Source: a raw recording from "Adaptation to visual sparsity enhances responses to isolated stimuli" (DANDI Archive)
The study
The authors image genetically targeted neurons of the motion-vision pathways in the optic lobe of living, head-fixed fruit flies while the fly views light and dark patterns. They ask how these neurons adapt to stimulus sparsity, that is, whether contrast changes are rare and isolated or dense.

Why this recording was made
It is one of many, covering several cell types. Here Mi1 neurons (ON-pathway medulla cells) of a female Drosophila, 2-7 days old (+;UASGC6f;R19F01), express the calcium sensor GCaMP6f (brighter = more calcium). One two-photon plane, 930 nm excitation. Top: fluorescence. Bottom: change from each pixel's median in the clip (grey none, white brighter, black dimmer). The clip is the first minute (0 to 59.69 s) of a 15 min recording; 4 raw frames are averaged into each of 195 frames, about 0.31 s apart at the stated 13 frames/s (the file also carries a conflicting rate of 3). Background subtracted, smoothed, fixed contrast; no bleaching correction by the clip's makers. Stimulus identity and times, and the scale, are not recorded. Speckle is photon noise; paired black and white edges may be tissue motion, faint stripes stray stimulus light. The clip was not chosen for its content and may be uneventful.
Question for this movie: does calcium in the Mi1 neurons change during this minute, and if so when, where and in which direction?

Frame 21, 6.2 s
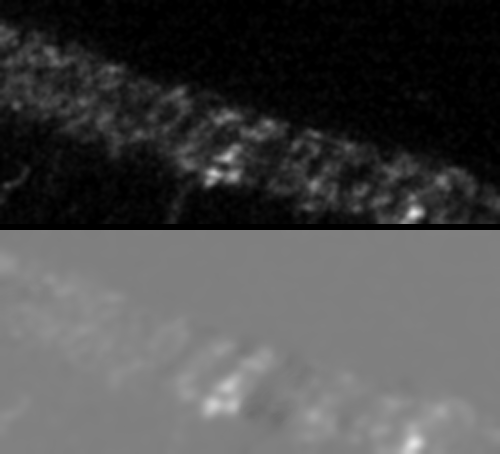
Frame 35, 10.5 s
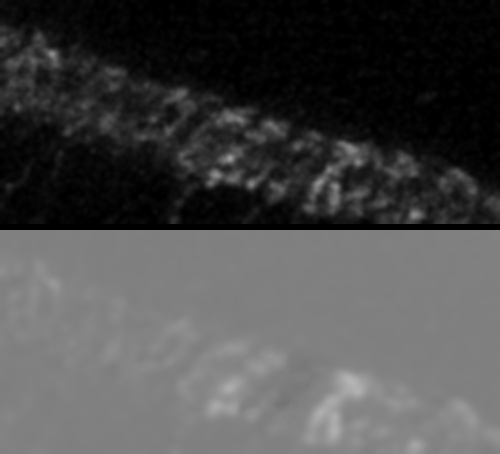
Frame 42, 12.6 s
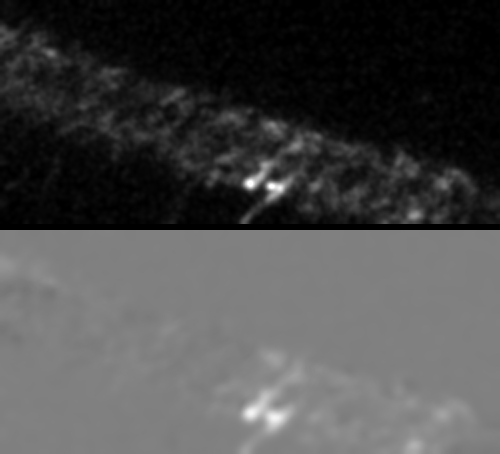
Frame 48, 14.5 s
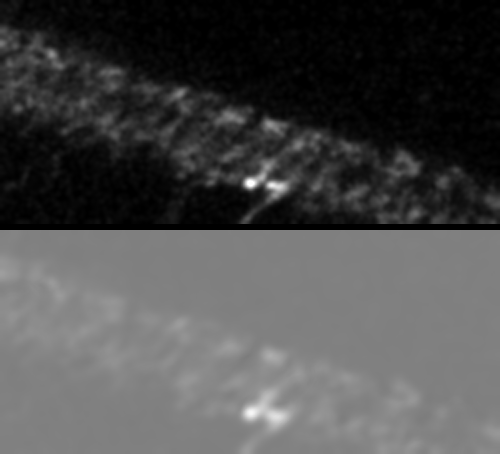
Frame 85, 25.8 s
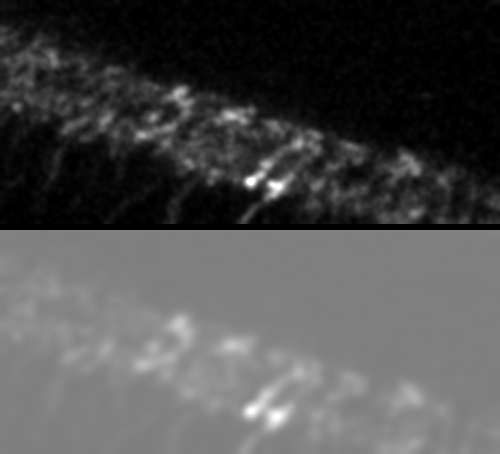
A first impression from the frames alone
One terminal switches into a calcium plateau of about 17 s and then leaves it. Seen: two deep spots, their oblique branches and one fibre brighten within about 1 s from 10.8 s without displacement. They stay bright through the shared responses near 13.5, 20 and 26 s. They then fall in steps from about 27 s, mostly before the tissue shift at 30.2 s. Neighbours keep rising and falling. Established: GCaMP6f decays in well under a few seconds, so the indicator alone cannot hold this plateau. Inference: this is a two-state, intrinsically sustained depolarisation or calcium-store release in one columnar cell that is usually treated as a transient ON unit, or an off-target cell of the driver line. A population average over this region would be dominated by the one cell.

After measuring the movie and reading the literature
One fly visual neuron stays "on" for 18 seconds
In one fly's visual brain, a single column-sized unit (one nerve cell or a tightly linked pair) rose about five-fold in calcium once, stayed high for roughly 18 seconds while its neighbours did not, and recovered; what caused this cannot be told from the recording.

What is missing comes first. There is no stimulus log, voltage, structural marker or cell identity, so cause and cell type are untested. The count is one event in one unit of one fly, and 0 of 5 other movies (two Mi1) show a match with a detector that finds this one.

The labelled band is probably the outer Mi1 arbor. Shared responses recur about every 6 s (7.7, 13.5, 20.0, 25.8, 32.0 s) and local events mostly last about a second or less. One unit differs. At 10.8 s two deep spots, two branches and a fibre start to brighten; half-rise is 11.1 s, half-fall 29.5 s, mean rise 5.5-fold. None of 59 copies of its footprint elsewhere rises (maximum ratio 0.79 against 5.0).

Could processing have produced it? Averaging four frames blurs events by 0.3 s and cannot stretch one to 18 s. Fixed contrast and gamma clip only the spots' tops, and the branches are sustained too. Motion is small at onset and surrounding texture is kept. The plane changes at 15.7-25 s, but levels before and after agree (1335, 1362). The excerpt of one minute cannot show how often this happens.

Two details were missed by the first reader. The unit was exceptionally dark beforehand: 0.40 of its surround, darker than all 59 null footprints (minimum 0.55). And it fired again alone at 47.4 s for about a second, which shows that the sensor there can decay fast and that both spots act together. The two spots covary strongly during the fall and later (0.96, 0.87), but not above controls early in the plateau (0.42), so 'one unit' is likely rather than proved.

The onset falls mid-way between shared responses. Against a purely internal state, the fall starts 1.3 s after the 25.8 s response, the tail ends about 1 s after the 32.0 s response, and an adjacent column was active just before onset. The fall is graded, not a clean switch. An internal or disinhibited state (about 0.4), sustained local drive (0.3) and an off-target or stressed cell (0.25) all remain open.

The nearest paper opened, PMC13211874, reports sustained Mi1 calcium plateaus during light, so the reader's premise that Mi1 is only transient is too strong. What is left as new is the isolation of one unit for about 18 s; ten searches found no such report, and the source paper was not available. The remaining 14 minutes and the stimulus log would decide. An average over this small region would be dominated by this unit.

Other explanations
1. Sustained local synaptic or visual drive, or lost feedback inhibition by column: about 0.3. For: Mi1 GCaMP6f has a reported sustained plateau during light (PMC13211874), an adjacent column was active just before, the fall begins soon after a shared response. Against: adjoining columns do not join. Needs the stimulus log.
2. Off-target cell of R19F01, or an abnormal/stressed cell: about 0.25. For: exceptional darkness before onset; the plateau pattern is weak in shared responses at 44, 50, 56 s (0.17-0.30) and absent at 4.3 and 7.7 s (-0.11, -0.20). Against: other local footprints vary as much, so this is not diagnostic; the unit recovers and later fires briefly.
3. Focus or motion as cause: about 0.04. Onset and most of the fall are outside the large shifts, though 1-3 px jitter occurs during the fall (frames 91-94), and may make its unevenness.
4. Slow indicator as sole cause: excluded by the about 1 s event at 47.4 s.
5. Clipping, repeats, bleaching, averaging: excluded as cause.

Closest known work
Nearest: PMC13211874 (opened, passages): Mi1 with GCaMP6f gives a transient then a sustained plateau during full-field light, back to baseline at light offset; C2 silencing raises the ON peak. Same: cell type and indicator, and sustained Mi1 calcium. Differs, and left as new: one columnar unit alone, about 18 s, without its neighbours.
PMC12672718 (opened, passages): Mi1 treated as transient, Mi4 and Mi9 sustained; no isolated plateau.
PMC11452489 (opened, passages): plateau depolarisations in cultured neurons; spikeless plateaus 200-500 ms.
PMC9884108 (opened, passages): non-spiking antennal-lobe cells, regionally isolated spontaneous activity; other system.
PMC7485980 (opened, passages): serotonin-evoked lasting calcium in L1/L2; population-wide; possible receptor expression in Mi1-like cells.
PMC6927941 (abstract opening only): store-linked events up to about 300 s in striatal neurons.

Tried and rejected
Focal change at onset: rejected. Slow indicator: rejected. 'Ignores the shared stimulus, hence off-target': dropped after control on other footprints. Suppression of neighbours: the near ring falls no more than the band. 'Neither onset nor fall relates to shared responses': narrowed to onset, since the fall starts 1.3 s after one. Edge runs in a check and the ring detector of a check (contaminated by the unit, found it poorly): replaced by a check. A second long column at x166: fluctuating during the plane change, not claimed.

